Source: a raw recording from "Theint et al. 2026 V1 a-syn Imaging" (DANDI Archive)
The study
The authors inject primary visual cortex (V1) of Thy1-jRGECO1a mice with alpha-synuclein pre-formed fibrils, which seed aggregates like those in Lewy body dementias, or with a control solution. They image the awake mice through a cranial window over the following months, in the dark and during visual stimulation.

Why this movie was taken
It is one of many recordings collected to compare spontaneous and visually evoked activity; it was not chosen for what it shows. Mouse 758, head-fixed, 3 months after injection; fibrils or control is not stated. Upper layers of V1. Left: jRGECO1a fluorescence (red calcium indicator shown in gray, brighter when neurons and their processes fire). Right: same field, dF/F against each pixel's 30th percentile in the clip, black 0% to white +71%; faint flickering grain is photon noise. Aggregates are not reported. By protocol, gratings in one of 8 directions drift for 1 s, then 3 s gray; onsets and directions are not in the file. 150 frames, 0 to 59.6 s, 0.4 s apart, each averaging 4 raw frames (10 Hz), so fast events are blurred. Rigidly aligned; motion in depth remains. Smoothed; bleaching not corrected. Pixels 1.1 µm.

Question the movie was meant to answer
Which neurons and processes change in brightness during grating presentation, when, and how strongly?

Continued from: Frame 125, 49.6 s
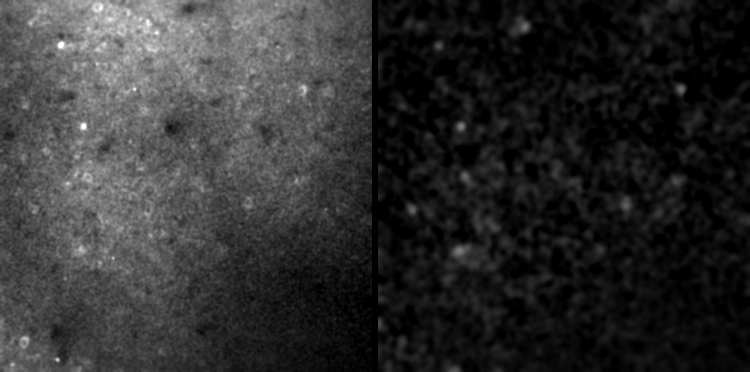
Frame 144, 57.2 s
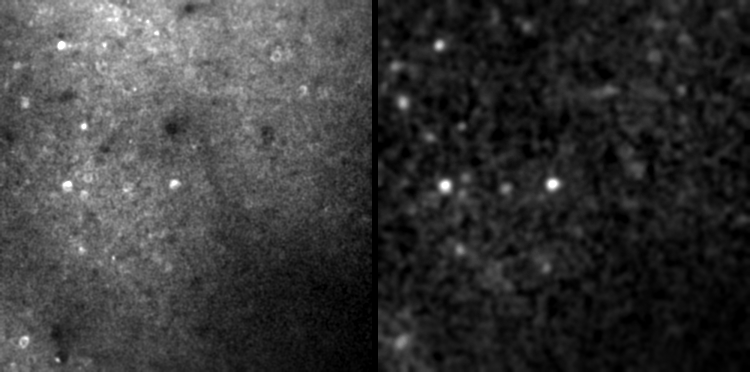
V1 keeps alternating between quiet and broad activation, but two rises now begin off the grating cycle. The neuropil climbs to about 11% at 51.2 s, a second before a response was due, and stays raised through 52.4 s. It rises again, to about 8%, at 54.8 s, roughly midway between expected responses, with a neuron near the top strongly active. A sharp rise of about 13% at 56.4 s then falls on the cycle and lasts to 57.2 s. The early rises weaken my reading of every broad rise as grating-locked; arousal-related or spontaneous drive probably contributes.

At 52.0 s an upper-left, a left-central and a lower-left-central neuron fire strongly. The last is active from 51.2 to 52.4 s, quiet at 53.6 s, strongest near 55.6 s and weaker by 57.2 s, probably from separate spike episodes. A left-side soma that appears at 54.8 s becomes very bright by 56.8 to 57.2 s, joined by a right-hand neighbour at 56.4 s and a central neuron at 57.2 s, as the lower-left corner cell rises again.

The same upper-right pair appears near 50.8 and 56.0 s. One member dominates first and the other later, each building and fading over several frames while silent tissue looks unchanged, which fits separate firing better than a recurring plane shift.

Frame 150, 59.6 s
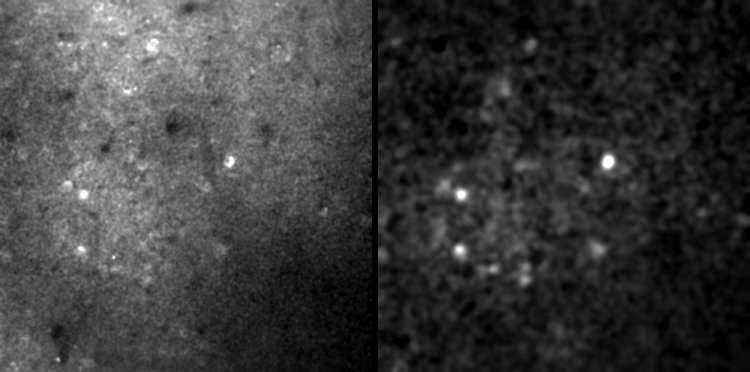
V1's shared response ends by 57.6 s and gives way to about a second of near-total silence, before a new ensemble appears with a neuropil rise. The left-central soma dims in steps from 57.6 to 58.4 s, as calcium clears, whereas the central neuron, bright at 57.2 s, loses more than four-fifths of its signal within 0.4 s. From 58.0 to 58.8 s almost no pixel exceeds baseline and the field falls to about 13% below it, the deepest lull of the movie. The compact upper-left cells and the lower-left corner cell fade with it, the upper-left ones gradually, and do not return. Image contrast is nearly normal at 58.0 s and slightly low by 58.8 s, so the lull is probably mainly a real fall in calcium, with room for a small loss of focus at its end.

At 59.2 s the neuropil recovers and a right-of-centre neuron emerges, becoming the brightest by 59.6 s, as continued spiking would produce. The left-central soma's right-hand neighbour and the lower-left-central cell then flare, while the left-central soma stays a faint ring.

This rise comes about a second before the next grating response was due, so spontaneous or arousal-related drive fits better. Like the rises at 51.2 and 54.8 s, it shows that timing alone cannot identify visual responses here.

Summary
Excitatory neurons in upper V1 sum thalamic and local cortical input. When they spike, calcium enters and jRGECO1a brightens. Somata report single cells, while neuropil reports many dendrites and axons together. Over the minute, V1 alternates between sparse activity, broad neuropil rises and quiet. Rises begin near 0.4, 4.4, 8.4, 12.4, 16.4, 20.8, 24.4, 28.4, 32.4, 40.4, 44.4, 48.4 and 56.4 s, and mostly last about a second, as brief grating drive would. The one due near 36.4 s is absent, the one due near 52.4 s merges with a rise that began at 51.2 s, and further rises near 31, 54.8 and 59.2 s fall off the cycle. Different somata dominate successive rises, such as the central chain at 12.4 s and the scattered dozen at 44.8 s, but a few return again and again. Silent tissue structure and vessels mostly stay constant, so most turnover and lulls are probably real changes in calcium. Contrast drops clearly only from about 17 to 24 s, where blur or motion in depth probably deepens the lull at 22.0 s; a few somata elsewhere also vanish faster than the indicator decays.

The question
The movie answers in part. Median neuropil rises by 7 to 21% dF/F across nearly the whole field with a 4.0 s rhythm, far more regular than chance. Another mouse viewing gratings shows the same rhythm, a third does not, and two recordings of this mouse before a black screen do not. Grating-locked drive is therefore likely, and gratings are known to drive reliable, widely shared neuropil responses in mouse V1 (PMC5519560). About 5 to 17 somata stand out during a rise, the strongest reaching or exceeding the 71% display limit. The left-edge neuron and one upper-right neuron are active in 11 of 15 cycles within about a second after the expected neuropil onset, and almost never late in the cycle, making them the best candidates for visually driven cells. Other somata brighten between rises, and 59.6 s shows strong cells off the cycle. Without onset times and directions, no neuron can be firmly called visually driven or given a preferred direction. Unknown treatment and aggregates also rule out any conclusion about alpha-synuclein.

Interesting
1. The left-edge and upper-right neurons usually peak about 0.4 to 0.8 s after the neuropil onset, and in most cycles, although eight directions were shown. They may be broadly tuned, respond late through recurrent input, or follow movements that the stimulus evokes; sound-evoked V1 activity, for example, can be predicted from small body movements (PMC9905016). That they recur is fairly sure; the cause is not. Test with stimulus times, directions, face video and running speed.

2. Cycle-locked neuropil rises weaken between about 28 and 42 s and fail near 36.4 s, while an equally large off-cycle rise appears near 31 s. A change in arousal may alter how strongly V1 follows the gratings; a weakly driving direction is another possibility. Confidence is low to moderate. Test with pupil size, running speed and many repeats of each direction.

3. Tiny spots near the lower-left vessel and in the lower left stay bright in every frame inspected, with little dF/F. They could be lysosomal jRGECO1a, known from mouse V1 (PMC4846379), or lipofuscin. Their persistence suggests that depth shifts there are small. Identity is uncertain. Test with spectral imaging, LAMP1 staining and a z-stack.

